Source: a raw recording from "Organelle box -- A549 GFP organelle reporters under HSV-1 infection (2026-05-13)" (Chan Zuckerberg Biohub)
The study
Live human lung adenocarcinoma cells (A549), each well carrying one GFP-tagged organelle marker, were left uninfected or given mCherry-tagged herpes simplex virus 1 (HSV-1) at MOI 3 and imaged on a spinning-disk confocal every 3 h. The collection lets organelles be compared with and without infection.

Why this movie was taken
It is one of 9 uninfected control fields (well A4) for VPS35, a marker for retromer / endosomes; 15 fields of well B4 are the infected counterpart. Four panels show one field: top left, GFP-VPS35 (maximum projection, which may not span the cells' whole depth); top right, label-free phase reconstructed from brightfield, one plane; bottom left, the virus's mCherry channel, one plane; bottom right, Hoechst (DNA), one plane. 0.352 µm per pixel. Eight frames, at 0, 3, 6, 9, 12, 15, 18 and 21 h after virus was added to the infected wells; this well received none. Contrast is fixed, with gamma 0.7 for fluorescence, and the brightest parts can saturate. Bleaching, drift and focus are uncorrected. Cells can move, divide or detach unseen between frames. Fields of one well may overlap and are not independent replicates. The field was not chosen for what it shows and may be uneventful.

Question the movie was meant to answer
Without virus, what do the VPS35 signal, the cells and their nuclei look like over 21 h, and does anything change?

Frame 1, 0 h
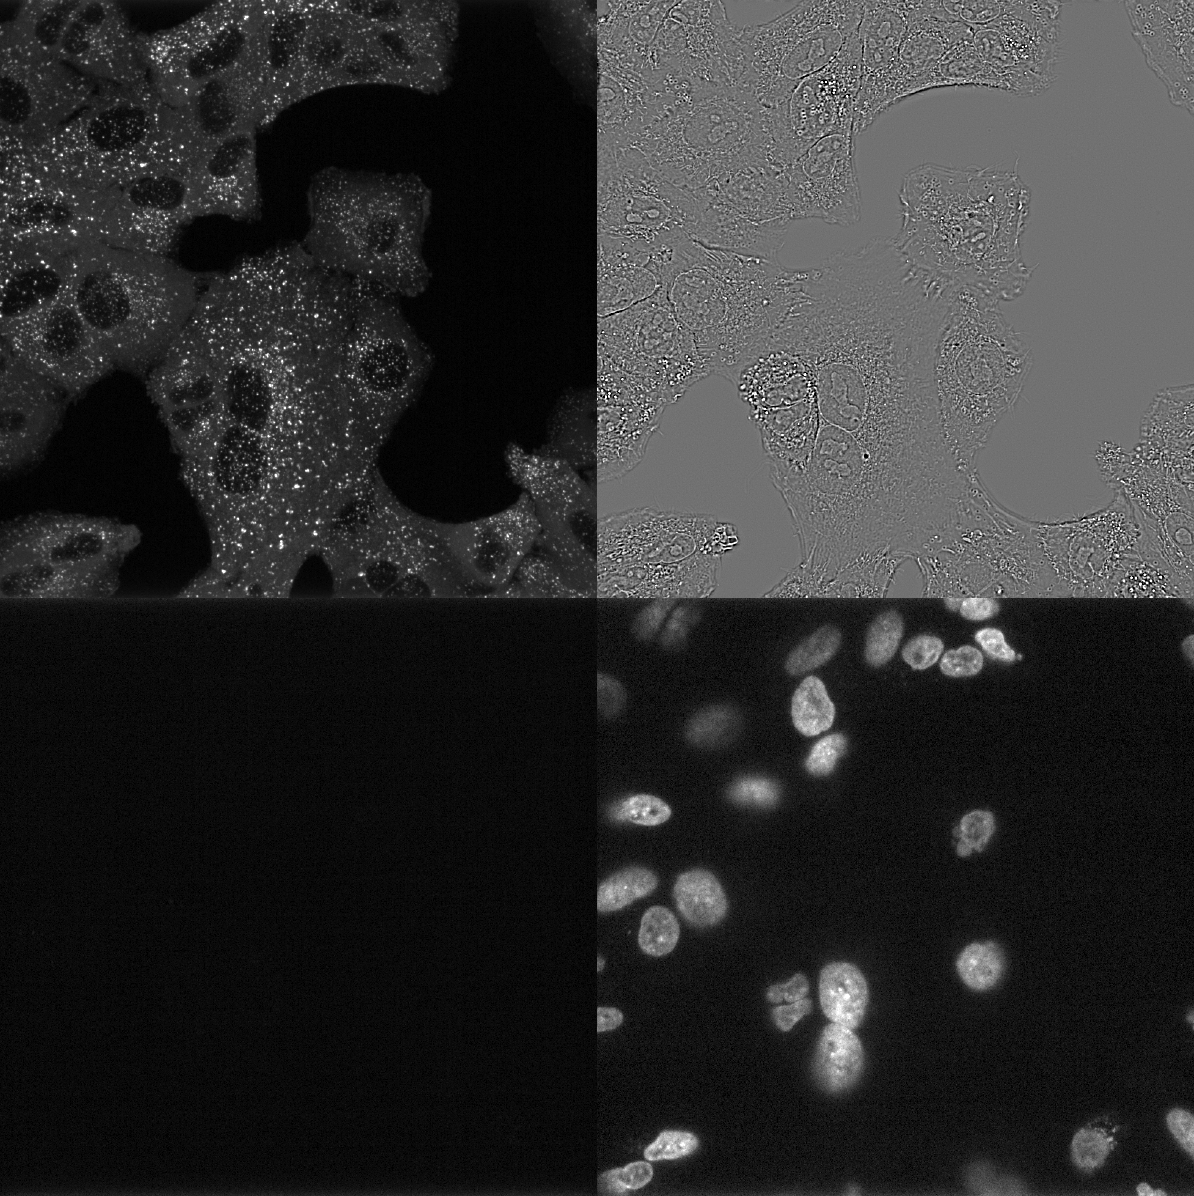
These A549 cells are lung epithelial cells that sort cargo through endosomes, and GFP-VPS35 reports where they do it. VPS35 is the core subunit of retromer, which is known to be recruited from the cytosol onto endosomes, where it retrieves receptors for return to the Golgi or plasma membrane and so spares them from lysosomes. HSV-1 could disturb this trafficking; this uninfected well shows what the cells do on their own over 21 h.

At the start the cells form spread, subconfluent sheets that cover about two thirds of the field, with free edges they could move or grow into. VPS35 marks many discrete puncta throughout the cytoplasm, probably endosomes, over a dimmer haze that fits an unbound cytosolic pool; nuclei are largely excluded. Puncta abundance and brightness differ between cells. A very large cell already crowds its puncta beside its nuclei, where the VPS35 signal is about twice that farther out. The mCherry channel is dark, as expected without virus.

The nuclei are mostly smooth, interphase ovals with visible nucleoli in phase, and I see no clear mitotic figure. The population is uneven, though: the giant cell seems to hold two abutting nuclei, its granular, vesicle-rich neighbour has paired, deeply lobed nuclei, and the cell at the tip of this group, bordering the large gap, has a budded nucleus. Lobing and paired nuclei could reflect earlier faulty divisions in this cancer line, but the vesicle-rich pair, with a line between its nuclei in phase, could equally be two newborn sisters. Irregular nuclei alone cannot be taken as infection damage. Faint nuclei may simply lie outside the single Hoechst plane.

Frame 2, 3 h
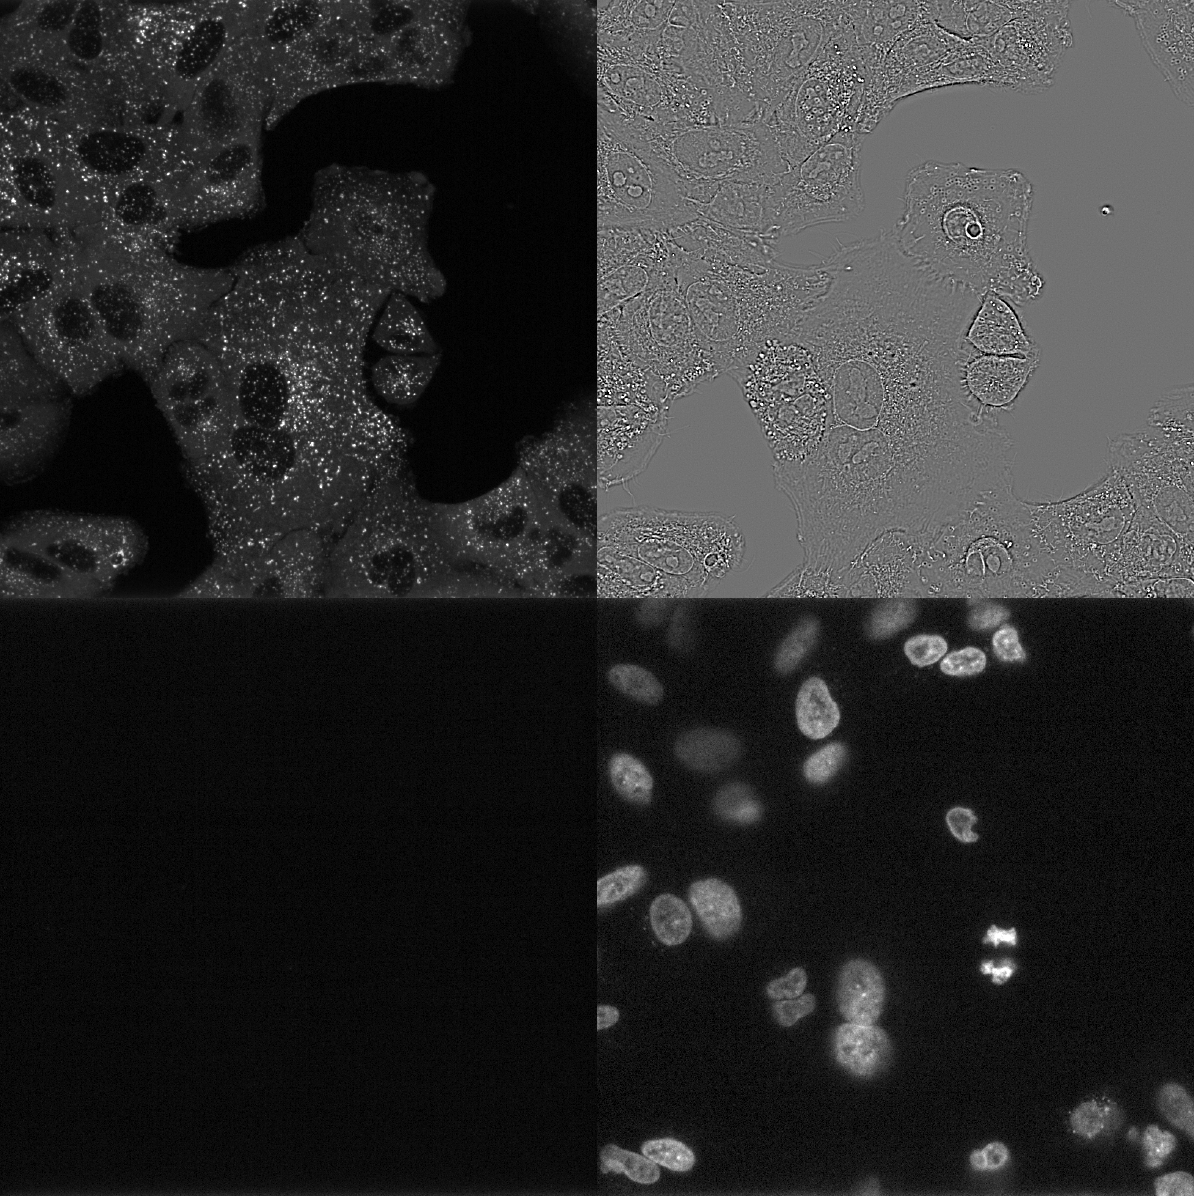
The uninfected cells are still cycling: the cell on the giant cell's free side, in interphase at 0 h, has gone through mitosis and is now in late division. Its single round nucleus has become two compact, intensely Hoechst-stained chromatin masses about 12 µm apart, one in each small, rounded daughter, with a boundary between them in phase that fits advanced cytokinesis. Both daughters hold VPS35 puncta, so both have inherited retromer-bearing endosomes. Abscission itself cannot be judged here.

The gap-edge cell's budded nucleus is now crescent-shaped, its notch facing a round, refractile body in phase, probably a vacuole or engulfed material pressing on it. Its shape can therefore change within hours, so faulty division need not explain it.

The giant cell keeps its VPS35 puncta crowded beside its two nuclei, as at 0 h and no more strongly, so this looks like its standing arrangement rather than a new inward movement. Elsewhere puncta remain abundant as cells shift within the sheet, and mCherry stays dark.

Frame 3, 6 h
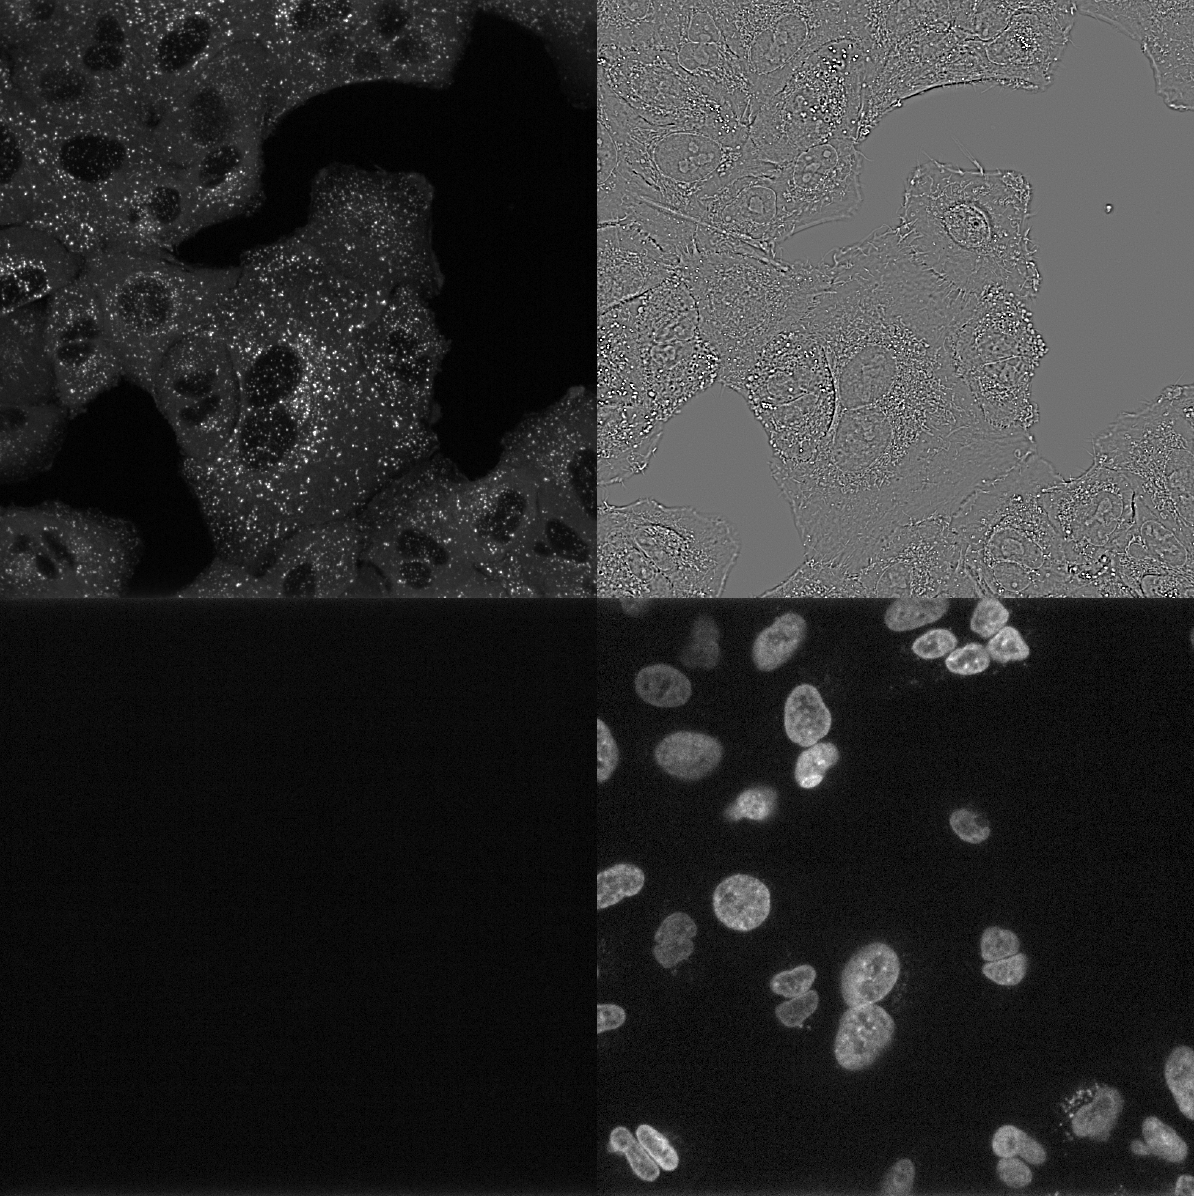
The division seen at 3 h has left mitosis within this interval: both compact chromatin masses have decondensed into smooth, interphase-like nuclei, and the rounded daughters have flattened, re-spread and filled the gap separating them from the giant cell. VPS35 puncta are dispersed around the new nuclei. These nuclei now abut along a flat face, and I cannot trace a clear membrane between them. They could belong to tightly apposed daughters or to one binucleate cell formed by failed cytokinesis; later separation would distinguish these.

A second cell, in the left sheet, has probably divided entirely between frames. Its single smooth oval nucleus of 3 h is now a dim, indented pair, seen as two separate voids in VPS35, with puncta clustered on the outer sides. Abutting nuclei are thus an early state of more than one new pair here.

The giant cell's VPS35 puncta remain concentrated around its nuclei, as do phase granules, so perinuclear clustering occurs without virus. The gap-edge cell's refractile body has shrunk to a small dark spot and its nuclear notch is shallower, consistent with reversible pressing. Sharper Hoechst detail in several nuclei probably reflects focus. mCherry stays dark.

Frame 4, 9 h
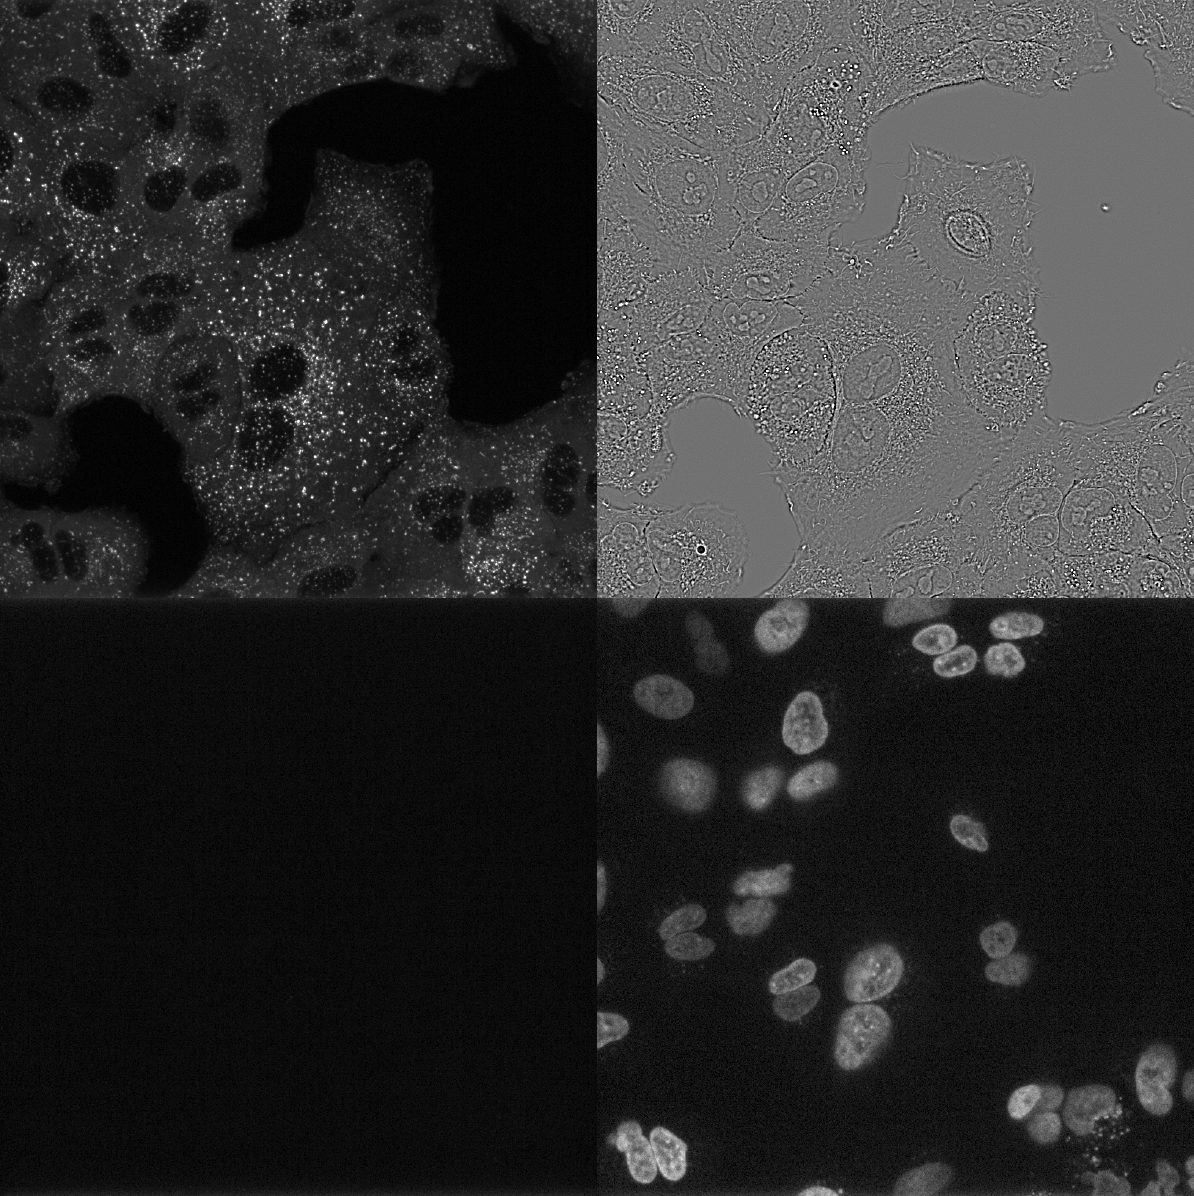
A third uninfected cell, in the sheet beside the vesicle-rich cell, has probably divided within this 3 h interval. At 6 h its nucleus was large, round and coarsely textured, plausibly G2 or early prophase; now two smaller, irregular nuclei lie about 13 µm apart in its place, dimmer in Hoechst and with nucleoli in phase, as expected of early G1. Mitosis itself fell between frames. VPS35 puncta surround both nuclei, so retromer-bearing endosomes again persist through division. Next to them, the left-sheet pair born by 6 h has resolved into two distinct oval nuclei, which supports that inferred division.

The first daughter pair has rounder nuclei that still touch. Their flat contact has loosened but no clear separation has followed, so failed cytokinesis stays possible.

The sheets are spreading: the cleft between the upper sheet and the giant cell's group has lost about a third of its area, and the inlet below the first daughters has more than halved as the lower sheet advances. The giant cell's perinuclear VPS35 clustering persists. In a granular cell at the lower edge, dense bright puncta lie near extranuclear Hoechst specks, perhaps dye or DNA in lysosomes. The gap-edge cell's nucleus has narrowed again, so its deformation continues. mCherry stays dark.

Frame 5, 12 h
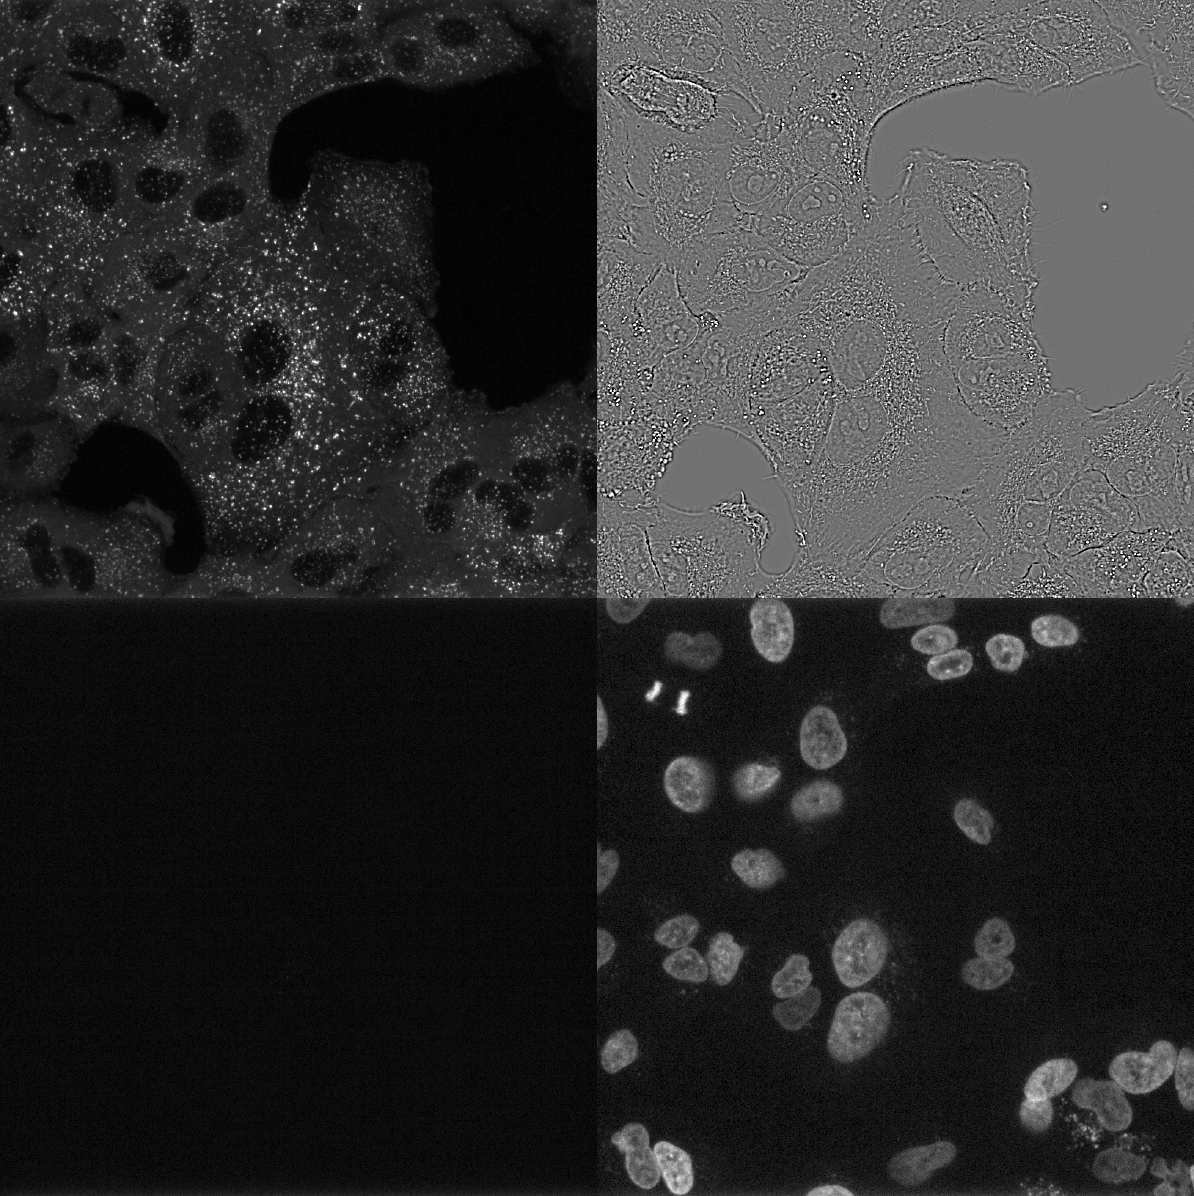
Another uninfected cell is dividing, this time caught in anaphase: in the upper sheet, where a smooth interphase nucleus lay at 9 h, two compact, parallel Hoechst-bright chromosome plates now sit about 11 µm apart along the cell's long axis. Phase shows the cell contracted, and dark clefts in VPS35 separate it from its neighbours, as expected when mitotic rounding pulls margins inward. Its VPS35 puncta are less than half as dense as in surrounding cells, though its rounded shape or the projection's limited depth could explain that.

The daughter nuclei that appeared at 9 h are now roughly 34 µm apart, one of them beside the left-sheet pair born by 6 h, which supports that inferred division and probably completed cytokinesis. The first daughter pair, by contrast, still touches within what looks like one cell outline. That keeps the binucleate explanation open, but the left-sheet daughters also remain side by side, so contact alone does not show that cytokinesis failed.

The sheets keep spreading: the cleft beside the giant cell has halved since 9 h, and a ruffled edge extends into the small lower gap. Perinuclear VPS35 clustering persists in the giant cell; mCherry stays dark.

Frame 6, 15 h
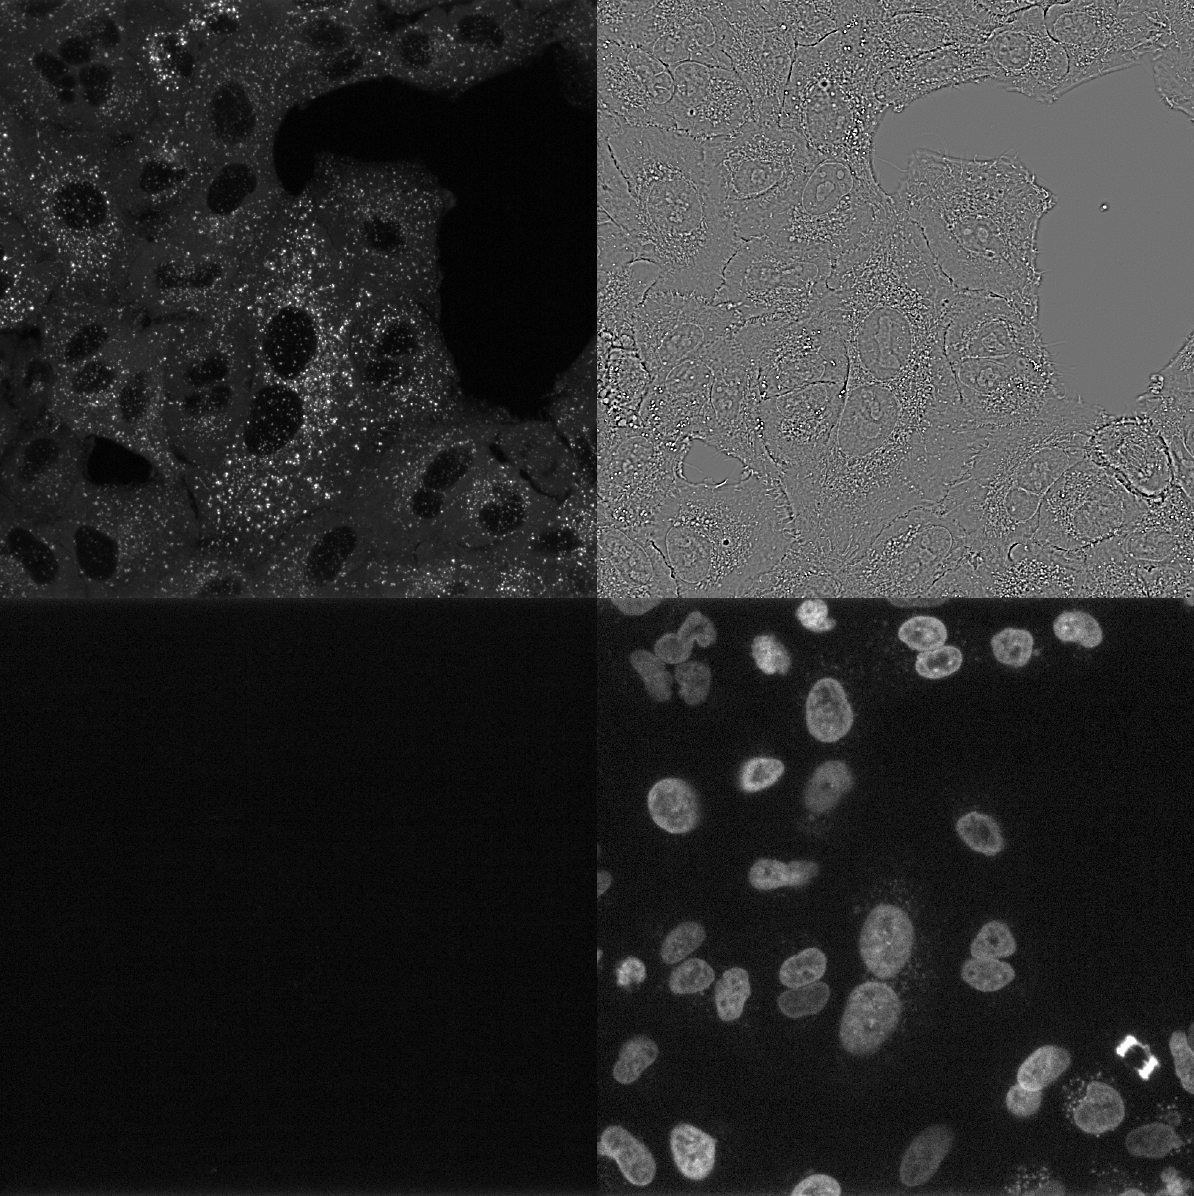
The uninfected cells keep dividing. The anaphase cell seen at 12 h has left mitosis: two dim, lobed nuclei now lie about 14 µm apart, and phase shows a boundary between them, so cytokinesis probably succeeded. In the lower sheet, the cell that held a bilobed nucleus is now in anaphase. Its two chromosome masses, about 10 µm apart, still look joined at their edges, either by trailing arms or by bridges. It too has rounded, with marginal clefts and sparse VPS35 puncta, so this appearance recurs in mitosis. At the left margin another cell has rounded, with one compact, bright chromatin mass visible, so it too is probably in mitosis.

In the upper sheet, two small, coarse, bright nuclei about 20 µm apart replace a large smooth one, probably newly formed daughters. VPS35 puncta cluster brightly beside them, perhaps near the centrosomes; in other cells, Rab11 recycling endosomes are organized at the centriole before abscission (PMC8933627), though that is a different endosome class.

Spreading cells have nearly closed the small lower gap, while the large gap has changed little. The gap-edge cell has flattened and its nucleus has broadened, fitting reversible deformation. The first daughter nuclei still touch, perinuclear VPS35 clustering persists in the giant cell, and mCherry stays dark.

